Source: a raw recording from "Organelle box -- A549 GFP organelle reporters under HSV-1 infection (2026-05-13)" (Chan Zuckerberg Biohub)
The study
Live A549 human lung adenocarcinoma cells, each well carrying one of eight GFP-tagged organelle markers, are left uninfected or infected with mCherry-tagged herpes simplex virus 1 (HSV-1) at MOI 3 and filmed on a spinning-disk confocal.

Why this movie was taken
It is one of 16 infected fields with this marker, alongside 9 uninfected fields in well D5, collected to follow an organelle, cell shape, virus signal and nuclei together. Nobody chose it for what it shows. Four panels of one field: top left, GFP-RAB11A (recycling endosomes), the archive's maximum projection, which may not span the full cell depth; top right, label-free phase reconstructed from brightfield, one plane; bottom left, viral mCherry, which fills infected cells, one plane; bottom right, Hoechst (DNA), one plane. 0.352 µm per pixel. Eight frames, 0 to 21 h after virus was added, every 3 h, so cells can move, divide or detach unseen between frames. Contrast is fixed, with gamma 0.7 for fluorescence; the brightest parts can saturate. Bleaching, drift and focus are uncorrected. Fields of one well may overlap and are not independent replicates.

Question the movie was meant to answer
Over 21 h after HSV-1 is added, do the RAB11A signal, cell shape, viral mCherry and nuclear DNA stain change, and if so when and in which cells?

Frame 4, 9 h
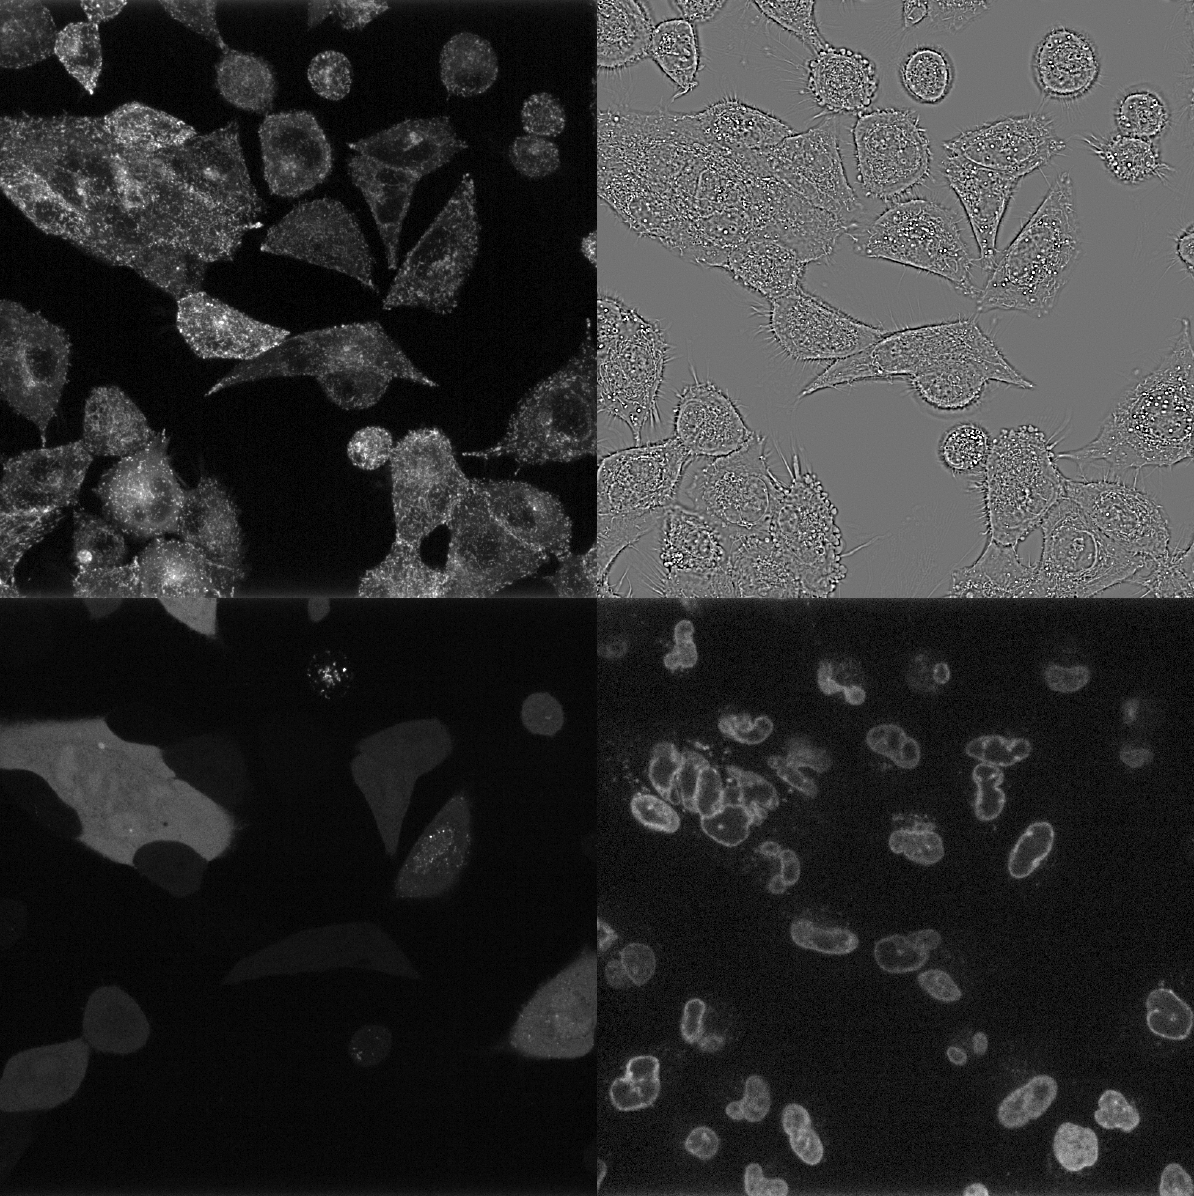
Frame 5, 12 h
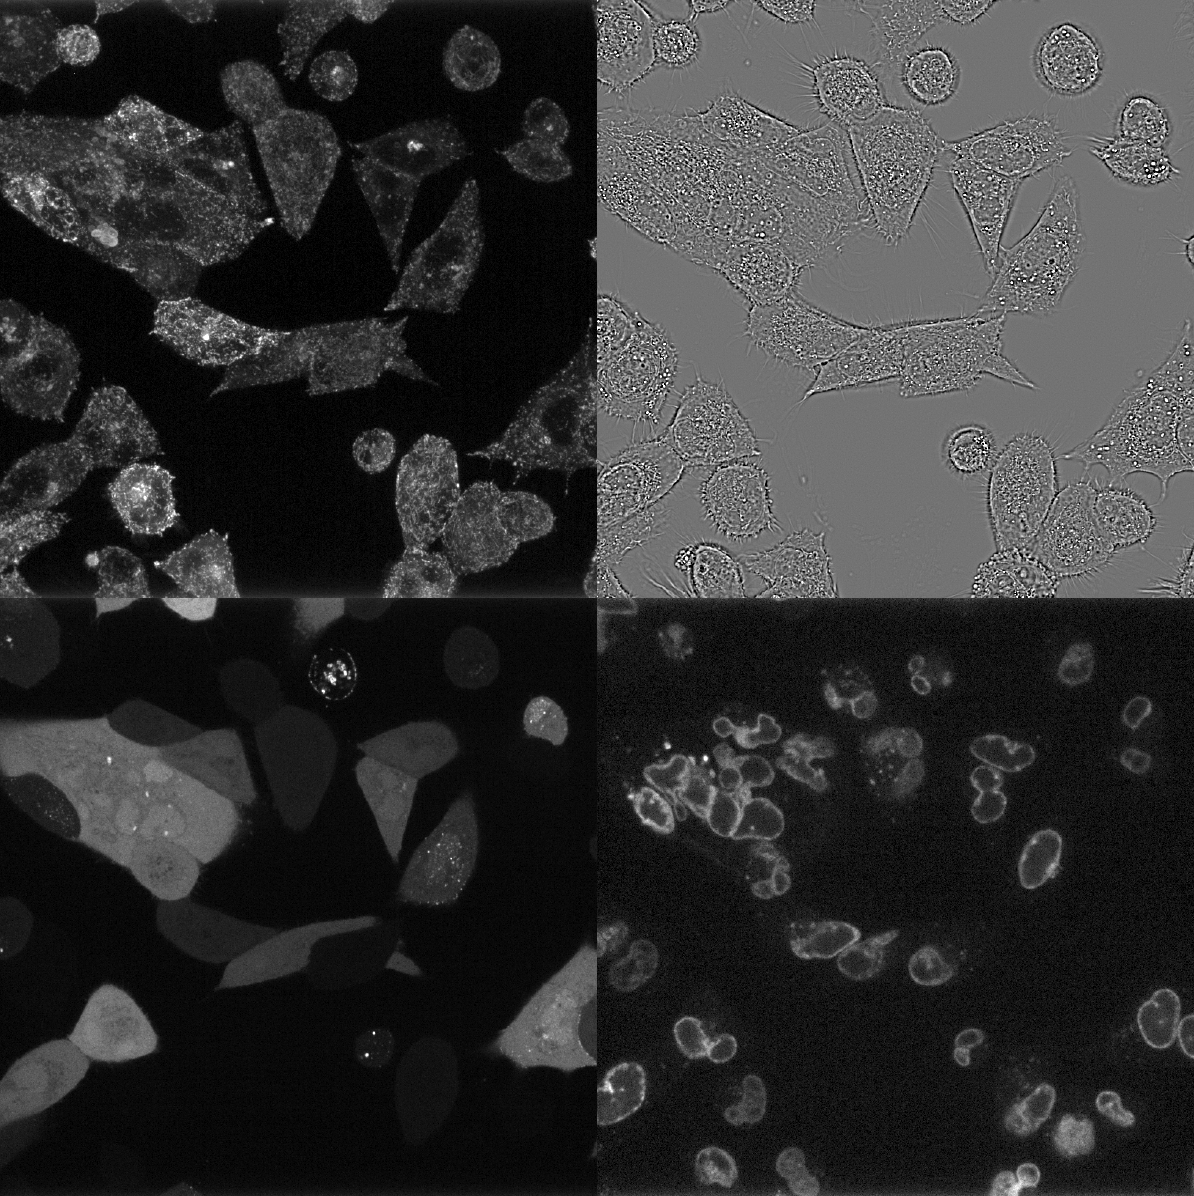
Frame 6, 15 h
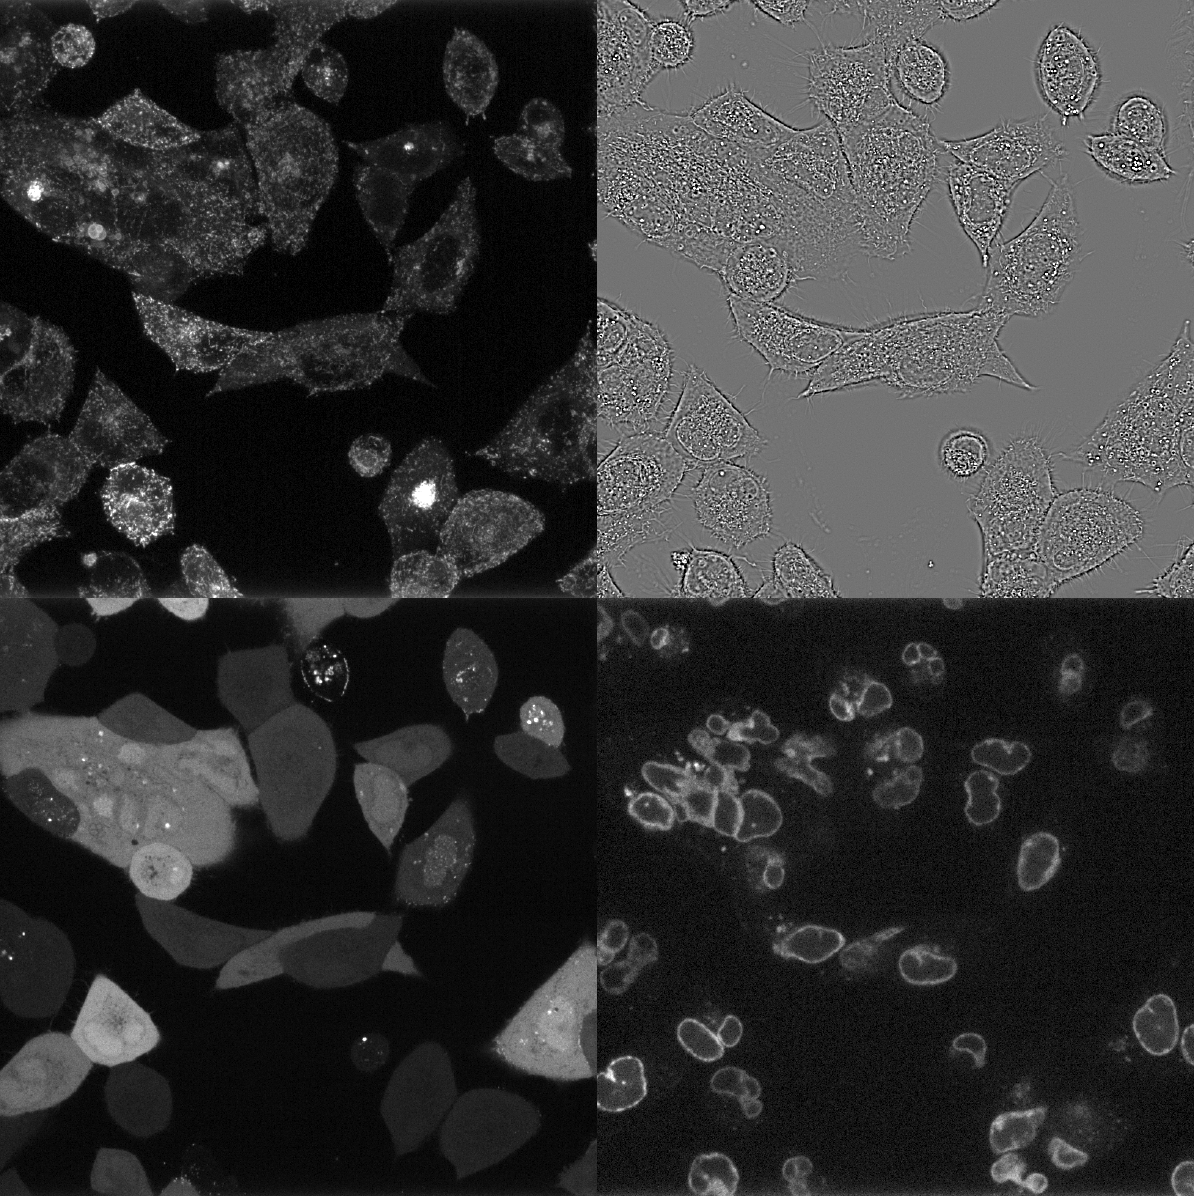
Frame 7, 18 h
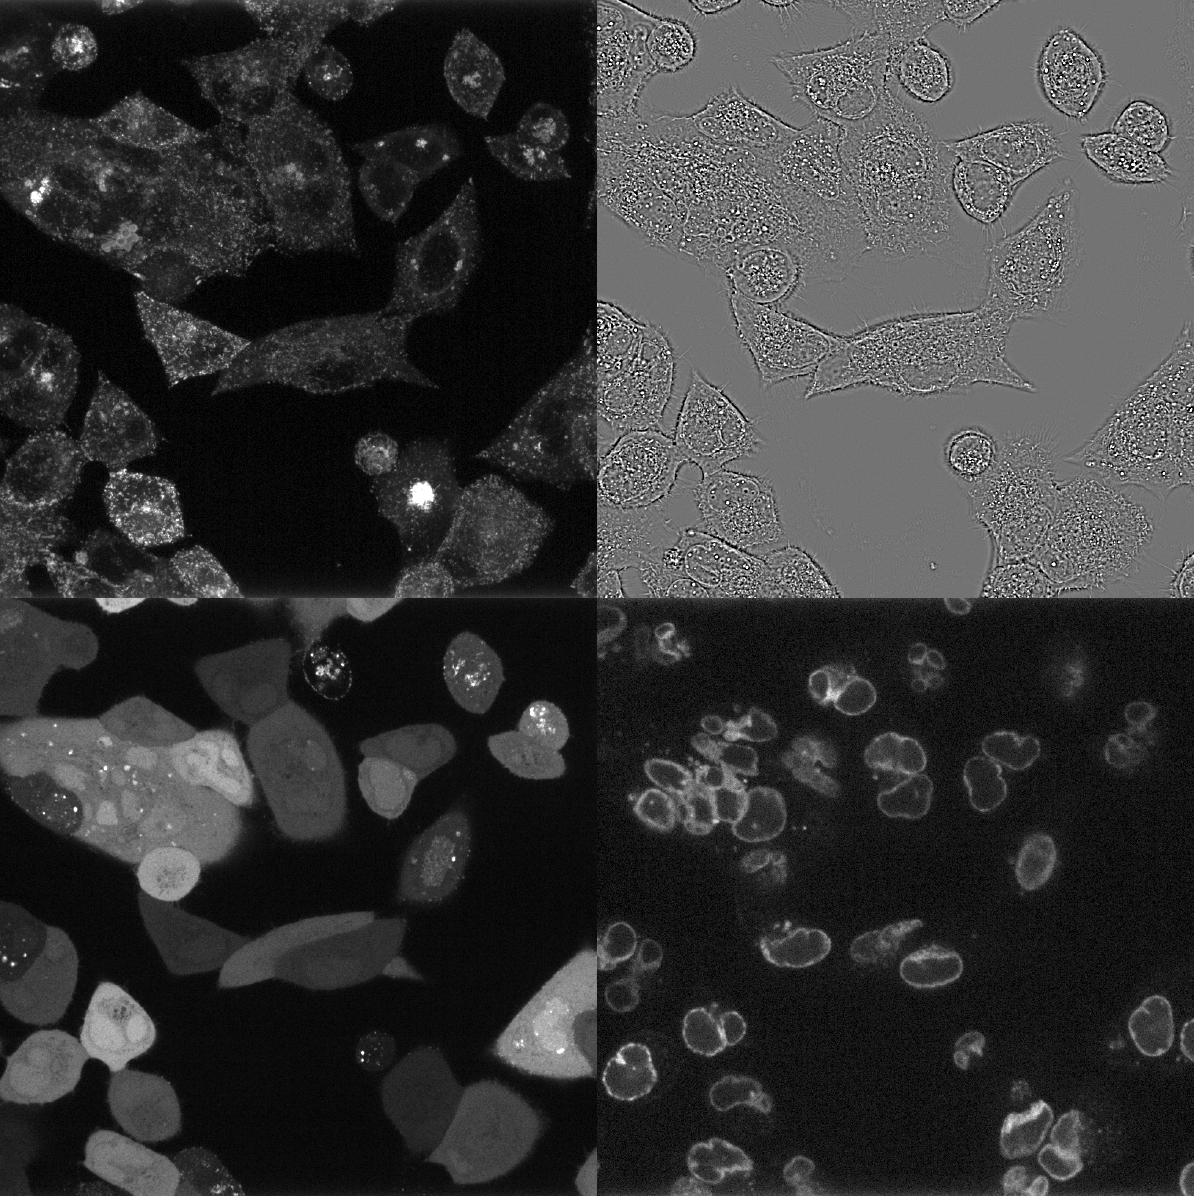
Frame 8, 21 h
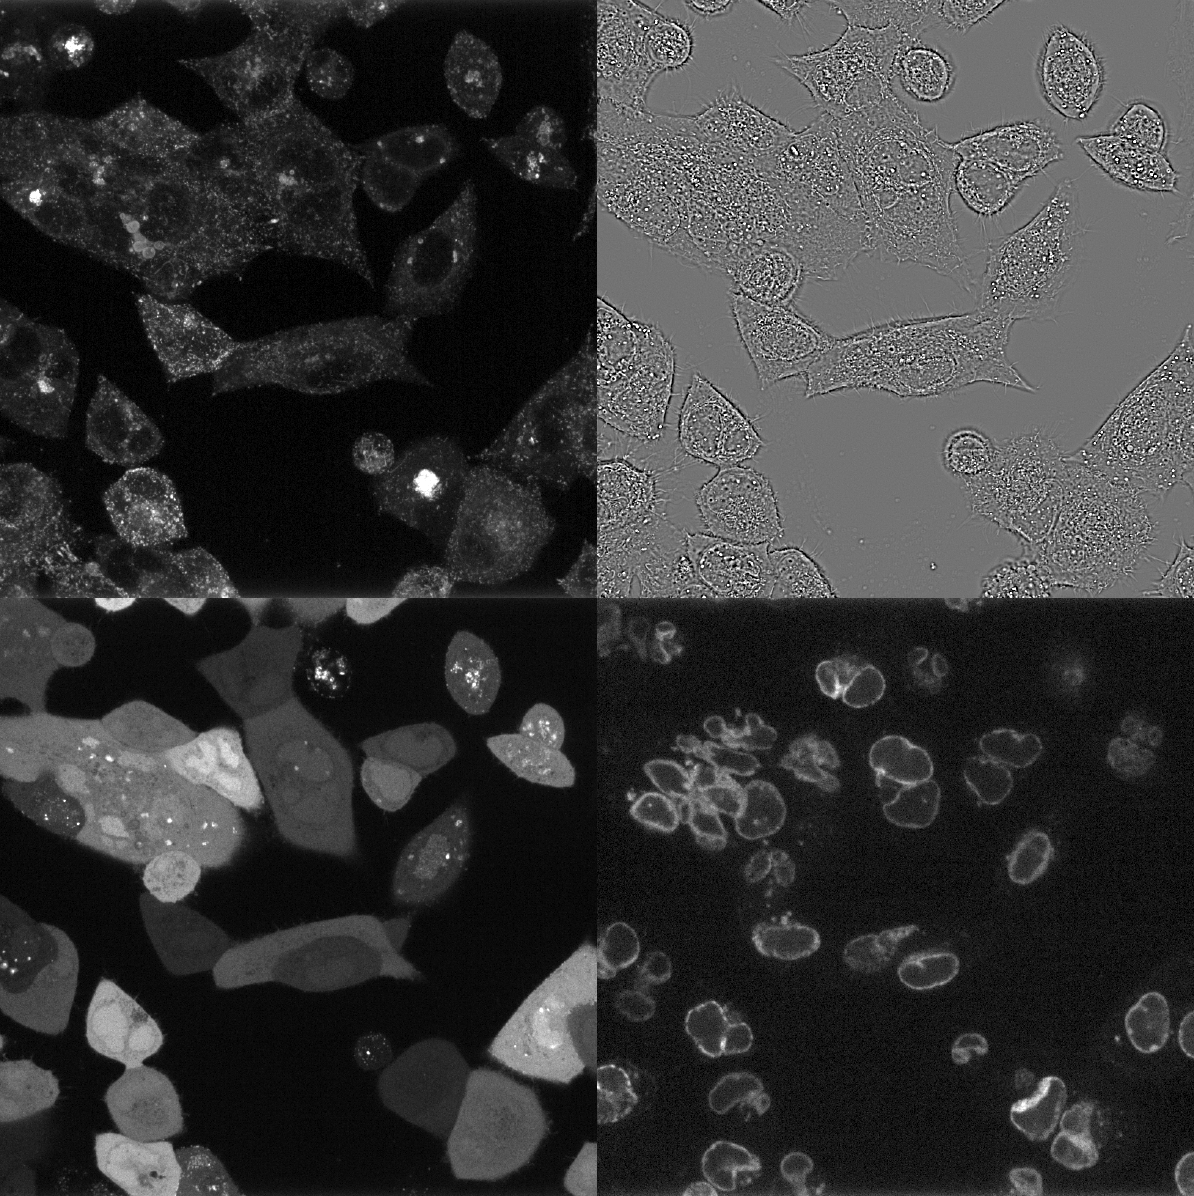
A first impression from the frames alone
Both cells already abnormal at 0 h acquire specks of mCherry instead of the usual even fill. Most infected cells fill evenly with mCherry. The two cells that looked damaged before any viral signal instead stay mostly dark and gain bright specks from 9 h. In the upper one the specks also outline the edge. Because both show it, dying cells may act as sinks that bind virions or debris released or shed by neighbours, or may express virus without keeping soluble reporter. The shared pattern is seen in the frames; the sink idea is inference.

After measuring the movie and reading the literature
Speckled odd cells are probably infected, not sinks
Two odd-looking cells gain bright red viral specks, but five damaged cells or fragments in sister fields do not show that pattern, so the two are more likely infected themselves than mopping up virus.

The first reader saw two cells, taken to be damaged before any viral signal, gain mCherry specks instead of filling evenly, and suggested that dying cells act as sinks for shed virus. What the specks are, and whether they lie in or on the cells, cannot be tested with these channels.

The specks are real: 16-24 in the upper cell from 9 h, many at its edge, and 3-8 in the lower; none in 16 uninfected frames. The mCherry is a single plane, so projection did not make them. The rest of the description holds for one cell each. Only the lower cell was visibly blebbing at 0 h; the upper was flat, with a lobed but uncondensed nucleus. Only the upper stays nearly dark; the lower begins a weak even fill at 6 h, before its specks.

A sink should work in other damaged cells. I followed five damaged objects in three sister fields, and none showed the pattern. A dying cell in C5_4 had no counted speck in eight frames, beside brightly infected cells; a free fragment in C5_9 had none in eight. A persistently blebbing cell in C5_9 stayed almost dark, and a blebbed cell in C5_10 later filled evenly (by eye). A blebbed cell in C5_4 filled strongly, though it also carried 6-20 specks at 9-12 h. Five objects from one well cannot exclude a rare sink. Specks also occur in an infected cell not flagged as damaged in the same field.

The positive case that both cells are infected is moderate. The weak signal between specks rises in both, and is higher over the nucleus in 10 of 10 cell-frames, but beats rotated masks clearly in only 4, three of them in the lower cell. Nuclei take on the hollow look of infected neighbours, with a measure that supports it only in the lower cell at 12 and 15 h. My earlier point that specks favour the nucleus did not survive: 22 of 28 in the lower cell against 15 expected, yet rotated masks often did as well, and the upper cell was mostly near chance.

The nearest paper opened, PMC11406995, shows tagged HSV-1 particles in the Golgi region and stuck to the surface of the cells that released them. That makes the upper cell's clusters and rim unsurprising, but linking them is inference: the record does not say what carries the mCherry. Clumped or lysosomal reporter is a live rival. Why one cell has so little even fill is unexplained. The best reading is ordinary variation between infected cells, at about 75%; the sink is at about 12%.

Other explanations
1. Sink: damaged cells bind shed virions or debris. For: upper rim and low even fill. Against: 0 of 5 damaged objects show it. About 12%; partial adsorption to the upper cell's rim is not excluded, and 5 objects cannot rule out a rare or cell-specific sink.
2. Clumped or lysosomal reporter in an infected cell: fits juxtanuclear clusters, not readily the rim. About 30% for the clusters. RAB11A match inconsistent: correlation 0.33 at 9 h, then -0.02, 0.20, -0.04, -0.16.
3. Mixed reporter forms in the virus stock (soluble and particle-bound). Untestable here. About 15-20%; a subtype of the infected-cell reading.
4. Autofluorescence or dying-cell artefact: 0 specks in 16 uninfected frames and in the dying cell. About 2%.
5. Spill from neighbours, focus or projection: mCherry is one plane and specks follow the cell over 5 frames. About 2% for the specks; some of the upper cell's even signal after 12 h could be haze from a touching neighbour.

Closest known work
PMC11406995 (passages opened), nearest: HSV-1 with mRFP-VP26 capsids or gM-pHluorin in Vero and MRC5 cells; puncta in the nucleus, Golgi region and periphery, and particles after exocytosis stay attached to the surface, largely immobile. Same: juxtanuclear and surface puncta. Differs: known particle tags, single-particle imaging; here the tag is unknown and the reporter is said to fill cells. Left as new: only that a nearly unfilled speckled cell occurs once in this A549 set.
PMC3432071 (passages opened): tagged VP26 forms nuclear aggregates depending on tag and cell type. Differs: known fusion; nuclear placement here is not established.
PMC12716837 (abstract only): eYFP-VP26/gM-mCherry virus assembly.
PMC4959669 (abstract only): alphaherpesvirus exocytosis routes.
Searches on dead cells as HSV sinks returned no report; that is a limited search.

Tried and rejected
GFP-threshold masks merged cells with neighbours; replaced by fixed circles. The first nuclear comparison used circles that included pixels outside the cell, which lowers the cytoplasm value; redone with eroded cell masks and rotations, which removed the nuclear-speck argument. RAB11A/mCherry correlation: no consistent match. Hoechst rim/core ratio: not informative for the upper cell. A bright-Hoechst search for more dead cells mostly picked up bright or mitotic living nuclei and was not used as a count. Debris at main (130,363) and C5_9 (483,428) was lost by later frames and not counted. A check was a failed script.

